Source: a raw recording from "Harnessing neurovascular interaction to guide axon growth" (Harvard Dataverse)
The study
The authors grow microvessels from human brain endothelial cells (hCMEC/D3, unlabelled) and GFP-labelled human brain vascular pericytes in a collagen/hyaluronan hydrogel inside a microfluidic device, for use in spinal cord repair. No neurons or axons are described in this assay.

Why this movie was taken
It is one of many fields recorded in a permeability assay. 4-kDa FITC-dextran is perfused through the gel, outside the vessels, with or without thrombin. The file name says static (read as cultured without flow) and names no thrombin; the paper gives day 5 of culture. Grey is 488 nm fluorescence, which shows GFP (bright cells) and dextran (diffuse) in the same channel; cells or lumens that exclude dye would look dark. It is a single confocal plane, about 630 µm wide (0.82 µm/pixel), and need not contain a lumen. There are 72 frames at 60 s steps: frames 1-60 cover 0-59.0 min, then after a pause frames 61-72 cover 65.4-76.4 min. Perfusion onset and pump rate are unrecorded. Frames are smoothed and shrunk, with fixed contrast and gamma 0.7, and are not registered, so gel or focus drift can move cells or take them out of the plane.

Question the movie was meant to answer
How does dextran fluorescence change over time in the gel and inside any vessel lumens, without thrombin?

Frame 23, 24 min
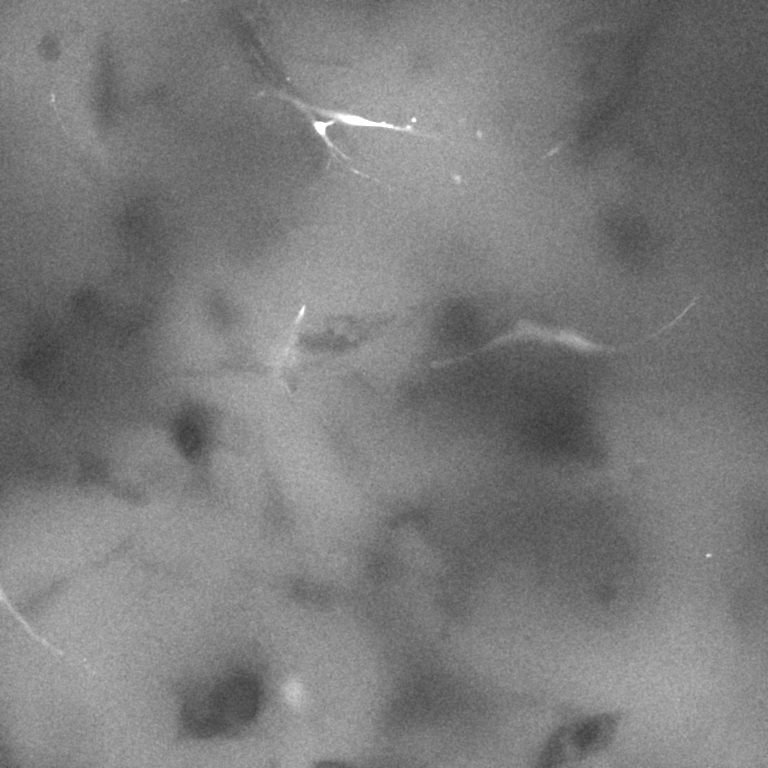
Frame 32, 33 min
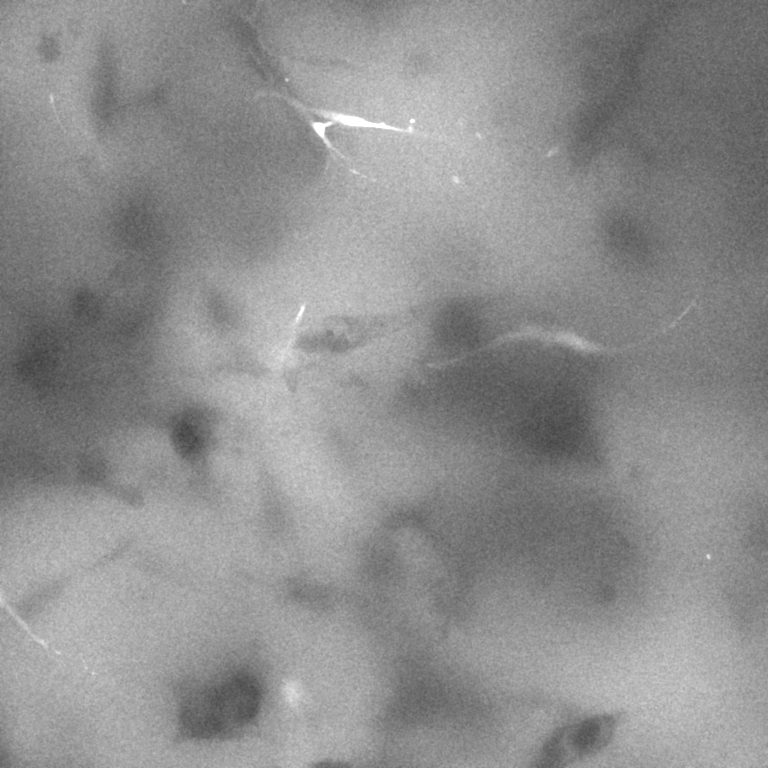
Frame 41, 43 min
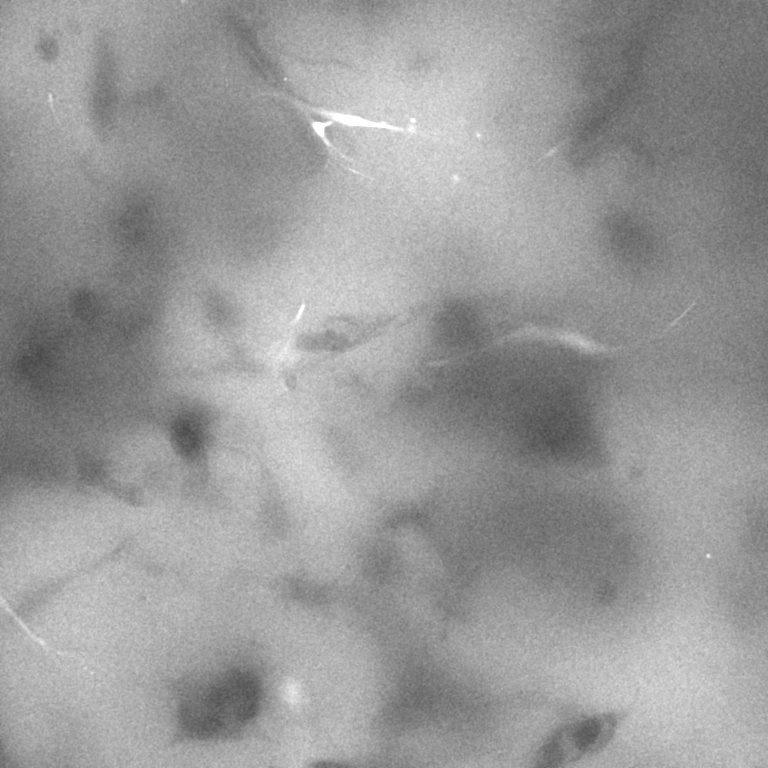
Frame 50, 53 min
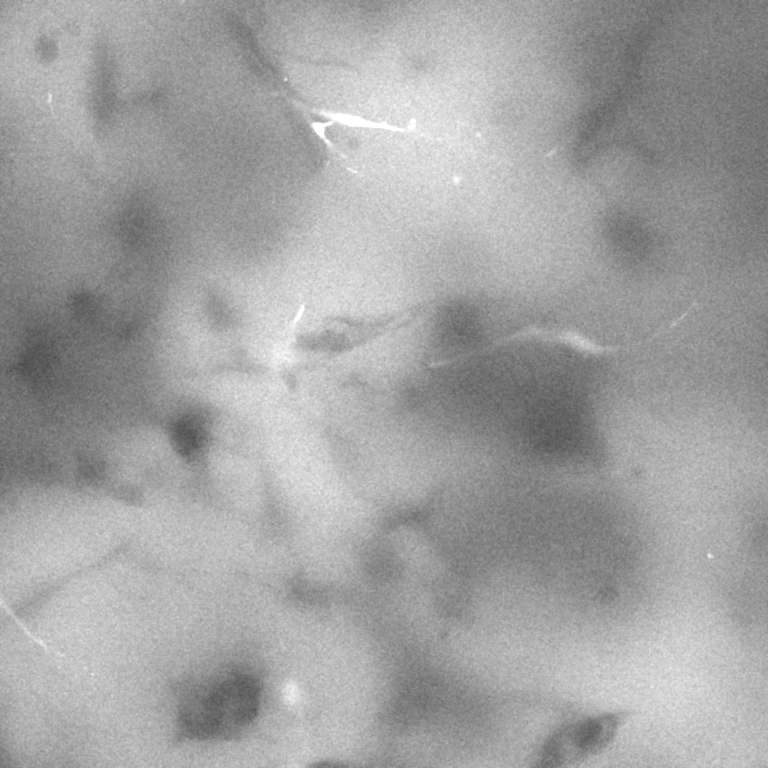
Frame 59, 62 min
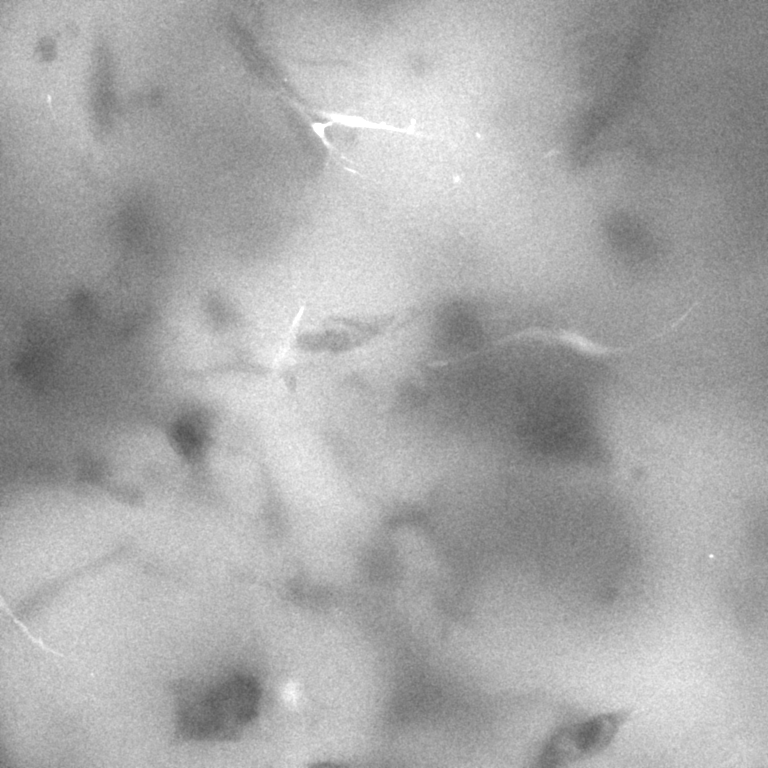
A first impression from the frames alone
GFP pericytes lie repeatedly along the borders of the large dye-poor regions. Seen: the central pericyte's arched body follows the upper border of the large dark region. A faint GFP streak, visible only in the first minutes, lay roughly where a paler cleft later separates that region from the next one below. The brightest pericyte sits at the corner of a dim polygon with a rather straight edge. A small V-shaped GFP process sits where the upper-right dim region begins. Known: pericytes lie along the outside of microvessels. Inference: some dim regions may be real tissue objects, such as wide vessels or endothelial sheets just out of plane, with pericytes on their margins. Shading or uneven illumination would not obviously place edges along cells. With only about four cells, chance or selective viewing is possible.

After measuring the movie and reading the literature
Pericytes touch dim-patch borders no more than chance
In this one field 7 of 13 glowing support-cell objects touch the blurred edge of a dim, dye-poor patch, and about 7 of 13 would do so if placed at random, so there is no sign here that these cells mark hidden vessels, although a habit shared by only a few cells could have been missed.

The claim needs two tests. One, z-stacks with endothelial staining, cannot be run on a single unlabelled plane. The other, distance of cells to dim borders against random placement, came out against it.

Pericytes normally lie on the outside of microvessels, so pericytes along the edges of dye-poor regions might reveal unlabelled vessels. The first reader named four such contacts. They exist: all four touch a dim border in three of four segmentations. The central pericyte runs nearly parallel to the upper border of the large dark region, and a faint GFP streak lies on the paler cleft below, which brightens as dye arrives.

They do not form a measurable pattern. Taking all 13 GFP objects from frames 1-3 and masking them out of the late image, 7 of 13 touch an Otsu border; random copies give 6.9. Three other segmentations give 6, 6 and 8, against 6.5, 6.9 and 9.2. Mean distances are no smaller than chance (p=0.33-0.81), gradients under cells are not significantly steeper (p=0.11-0.35), and 2 of 13 lie within 20 degrees of parallel. Removing three doubtful objects, or using single frames instead of the average, changes nothing, so averaging did not produce the null. Smoothing and the single plane remain in all versions.

Evidence the other way: the named four alone are closer than chance in every segmentation, though not significantly (p=0.08-0.24), and they were picked by eye. The central cell reaches p=0.03 in one segmentation and 0.63 in another. Power is high if most cells follow borders but only 36-43% if four do. Among five sister movies, one was nominally positive by distance (p=0.044, 3 objects), another by gradient (p=0.026), and two by best-four selection; pooled, 29 objects sit at the 51st percentile. In one of these fields, cells flank a straight band that looks like device or optical shading (inferred).

What the dim regions are remains untested. Their brightness relative to gel is nearly steady or drifts slowly after frame 10-15, without marked late filling, but an in-plane dark cell behaves alike. Border blur does not decide either. The main regions are roughly 100-120 um wide by local threshold, against 12-13 um lumens in the paper, and the record warns that a field may hold no lumen.

The passages read in the source do not report this measurement. Pericyte association with verified tubes is known (PMC3877341; PMC11219904), so nothing is left as new.

Conclusion, limited to these 13 objects and 29 sister objects: single contacts are real, repeated border placement beyond chance is not shown, and the vessel reading is unproven.

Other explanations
1. Some dim regions are wide vessels or endothelial sheets near the plane, with pericytes on their margins (about 12%). For: the central cell is 12 deg from parallel; brightness steps from 0.41 below to 0.52 above it; the streak lies on the cleft; the named four are nearer than null, though not significantly. Exclusion without filling would also fit an intact vessel. Against: no enrichment over 13 objects; inscribed diameters of the main local-threshold regions are 122-148 px (100-121 um) against 12-13 um lumens in the paper. Untested: endothelium and depth.
2. A true but weak association in a few cells, not necessarily with vessels (about 9%). For: low power for 3-4 cells; nominal positives in 0725_field01, 0725_field17 and n3_field02. Against: the pooled sister fields sit at chance.
3. GFP light or reduced visibility inside shaded zones makes cells seem to sit on edges (about 4%). For: late frames mix GFP and dye. Against: GFP was masked before borders were drawn, and the cleft's excess grows with dye.

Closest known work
Nearest opened: PMC3877341 (passages). Human endothelial cells and pericytes randomly mixed in 3D fibrin; about 70% of pericytes associate with tubes by 48 h, on the abluminal surface. Same: 3D co-culture and pericyte position. Differs: tubes were verified; here the dim regions are unverified and no enrichment is found. Nothing is left as new.
PMC11219904 (opened, passages): GFP human brain vascular pericytes recruit to endothelial tubes, with CD31 staining; same pericyte type, endothelium labelled there and not here.
PMC6379421 (opened, passages): the source; same assay, no such measurement.
PMC6168557 (opened, passages): attenuation shadows in light-sheet imaging; only an analogue, different microscope.
PMC6551886 (not opened; abstract opening): brain pericytes and endothelial barrier in 2D and 3D.

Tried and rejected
Tried: four segmentations plus three thresholds in an independent run; touch counts; gradient at three scales; whole-mask shifts (p=0.33-0.67); best-four selection; orientation; exclusion of three doubtful objects; single frames; power with 3-8 aligned cells; dim/bright time courses; edge widths; five sister fields.
Rejected as evidence: late-frame GFP edges, because GFP itself makes borders; dim/bright ratios in the first frames, where very low display values make them unreliable; constant ratio as proof of shading, because several ratios fall and a dark cell behaves the same; broad borders as proof of out-of-plane origin; the large-region test in n3_field14 at strict thresholds, where almost none exist. Correction to my first draft: two cells described as 78 and 99 px from borders have those mean distances; their nearest points are 43 and 51 px away.

